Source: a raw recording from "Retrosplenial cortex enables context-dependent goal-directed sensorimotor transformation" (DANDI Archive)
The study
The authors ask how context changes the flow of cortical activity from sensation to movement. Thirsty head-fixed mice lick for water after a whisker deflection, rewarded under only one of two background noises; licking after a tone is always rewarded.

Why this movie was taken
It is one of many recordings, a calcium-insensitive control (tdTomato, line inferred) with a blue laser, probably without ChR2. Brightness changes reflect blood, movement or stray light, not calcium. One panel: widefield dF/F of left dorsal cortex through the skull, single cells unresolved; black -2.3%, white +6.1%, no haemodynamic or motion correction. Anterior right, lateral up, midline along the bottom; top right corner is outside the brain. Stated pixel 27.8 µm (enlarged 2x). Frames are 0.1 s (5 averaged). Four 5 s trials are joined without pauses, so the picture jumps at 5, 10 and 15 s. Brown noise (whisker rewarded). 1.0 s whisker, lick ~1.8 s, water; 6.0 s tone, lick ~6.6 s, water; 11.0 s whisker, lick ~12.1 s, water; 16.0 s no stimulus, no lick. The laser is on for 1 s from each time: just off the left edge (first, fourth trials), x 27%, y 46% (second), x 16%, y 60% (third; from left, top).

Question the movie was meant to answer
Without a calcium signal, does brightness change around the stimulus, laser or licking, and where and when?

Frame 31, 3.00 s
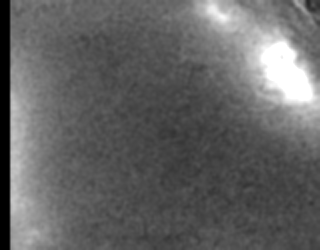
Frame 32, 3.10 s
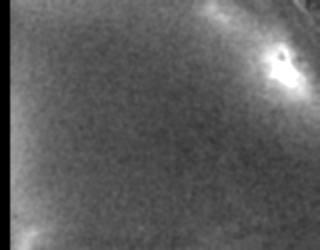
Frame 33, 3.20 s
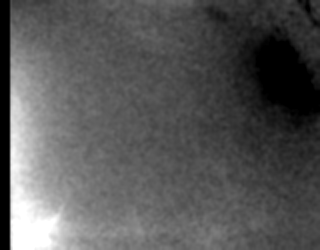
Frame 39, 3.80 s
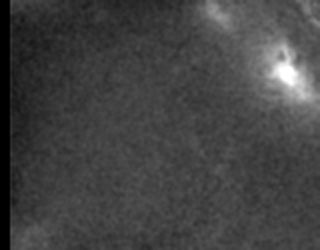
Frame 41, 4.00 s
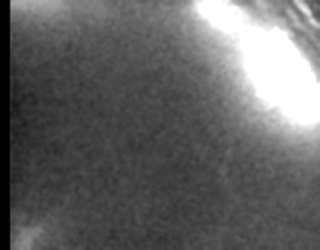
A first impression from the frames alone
Surface vessels seem to brighten during licking and darken in the quiet trial, together with the posteromedial corner. Seen: around licking (2.2, 6.8, 12.5 s) several branching lines joining the midline are mostly bright, while the corner and midline are saturated. In the trial without cue or lick (16.4-17.0 s), dark lines appear in similar medial and frontal places, and by 17.0 s the corner is dark too. Sideways displacement should give paired bright and dark edges. Such pairs are present frontally, but several medial lines look one-signed. Inference: veins and a large sinus may empty during licking, perhaps squeezed as the brain presses on the skull, and fill during quiet. This is an alternative to the notes' reading of displaced vessel edges.

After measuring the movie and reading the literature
Surface brain veins often brighten around licking
In two mice whose brain glow should not depend on nerve activity, surface vessels joining the midline brightened in 7 of 10 licking trials and darkened at other times, most simply because they held less and then more light-absorbing blood, although blood was not measured.

What could not be tested comes first. Raw brightness, haemoglobin, vessel diameter and body video were not available, so blood loss and its cause are inferences.

The movie is a control: its protein, thought to be tdTomato, should not follow nerve activity. Blood absorbs its light, so a vessel losing blood should brighten.

The lines are real. In 3 of 3 lick trials the same branching vessels joining the midline brighten, with maps agreeing at r=0.75-0.85. In the one trial without cue or lick they reverse: the frontal vein goes from about +0.4% to -0.2%. Vessel-shaped brightening and darkening appear in 5 of 5 control movies from two mice.

Could motion explain it? I compared profiles with simple models. A shift gives a bright edge beside a dark one, and a small focus change gives a bright core with dark flanks. A change in absorption gives one broad peak, as the frontal vein does in all five movies. Motion is nevertheless present: the corner vein is lopsided, frontal branches show paired edges, and one mid-vein window looks partly like defocus. A faint, very wide blur is not excluded. Added light fits some movies, but in one the vein brightens while its surroundings darken.

The link to licking is a tendency. Mean vessel brightness after the cue rises by more than 0.05% in 7 of 10 lick trials and 0 of 10 no-lick trials (within-movie permutation p=0.008). Three lick trials show no clear rise in that window. Vessels are also dark before some cues and soon after some licks, and bright at the start of one no-lick trial. Quiet is therefore not what makes them dark, and the corner does not follow them in the main movie. The laser is not needed.

Do vessels change before the lick? The traced frontal vein does in 3 of 3 trials of this movie, but the full vessel mask leads in only 3 of 10 across movies. Broad corner and lateral changes lead in 10 of 10, yet these may be brain tilt. Preparation is not shown.

The likeliest account is a brief fall of blood absorption in medial veins around movement, with recovery or overshoot; compression is one untested cause. The nearest paper I opened reports early haemoglobin loss in large draining veins when mice walk (PMC11931294). GFP brightness is known to follow vessel occlusion (PMC12119086). The passages read in the source do not report vessel signals. What remains new is the lick-task setting. Green reflectance with body video, on raw registered frames over whole sessions, would decide it.

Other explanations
Sideways displacement: about 5% alone, about 90% as an added component. For: paired frontal edges, lopsided corner vein. Against: a shift gives a strongly odd profile, the bright frontal vein does not (odd/even 0.00-0.11 in bright windows of 5 movies).

Focus or height change: about 15%. For: lick trials carry large tilt-like field changes (lateral -2 to -4.5% in 10 of 10). Against: the blur small enough to give a 0.4% core predicts flanks of -0.4 or so and ratios near 2, while frontal flanks are mostly 0 to -0.1 and ratios 7-10. Not excluded: very wide blur (8-15 px) gives ratio 7-9 with almost no flanks, but cores of 2-27%, so only a faint wide-haze component would fit; vessel contrast in raw brightness is unknown.

Added stray light: about 10%. For: vessel and surround correlate in the main movie (r=0.65, slope 0.19), 16214363 (0.56) and 16214368 (0.33). Against: -0.15 and -0.40 in the two PB197 movies; in 16214344 the vein core is +0.65% while its surround is -1.19%.

Laser: below 2% (see best explanation). Calcium: excluded if the inferred tdTomato label is right.

Not separable here: active constriction, oxygenation change, hyperaemia, general body movement.

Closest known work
Nearest: PMC11931294 (opened), Eyre et al. 2025. In awake head-fixed mice, large draining veins of the sagittal sinus lose total haemoglobin early at locomotion onset, before cortical vessels gain it; intracranial pressure is discussed as a possible cause. Same: vessel class, direction, midline location. Differs: walking and haemoglobin spectroscopy through a thinned window, against lick trials and calcium-insensitive red fluorescence through intact skull. What is left as new: the same-looking signal around licking, and its reversal, as a contaminant of red widefield imaging.

PMC12119086 (opened): GFP brightness varies with vessel occlusion in behaving mice, two-photon and widefield. Same: calcium-insensitive reporter of haemodynamics. Differs: no midline veins or licking in the passages read.

PMC4764666, Gao and Drew 2016 (not available; known via PMC11931294): dural constriction and intracranial pressure rise with locomotion.

PMC4181491 (abstract opening only): most dural vessels constricted during locomotion.

Garborg et al. 2025 preprint (citation only): brain motion driven from the abdomen.

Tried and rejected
Rejected: 'dark only in quiet'; 'every lick trial brightens' (7 of 10 above +0.05%); vessel/corner lockstep in the main movie (r=0.31; 0.40-0.87 in the others); my own first claim that vessels lead the lick by 0.5-0.8 s, which holds for the traced frontal vein only.

Weak: a fit of the main vessel component to vessel, shift and blur terms (0.033 against 0.005-0.009), as the terms are not independent.

Uninformative: later minimum in vessel brightness, negative or zero in 10 of 10 lick and negative in 10 of 10 no-lick trials.

Could processing make it? Joining trials makes steps at 5, 10 and 15 s, but the changes occur within trials. Subtracting a fixed percentile per pixel cannot create a time course, though it sets which state looks bright or dark. Averaging 5 frames, smoothing and enlarging blur vessels and could hide narrow paired edges. Clipping prevents measuring corner peaks. dF/F itself turns added light into vessel-shaped brightness, treated as a rival. Clips are short excerpts, so 20 trials may not represent the sessions. Ten searches found no paper on draining veins in licking mice.

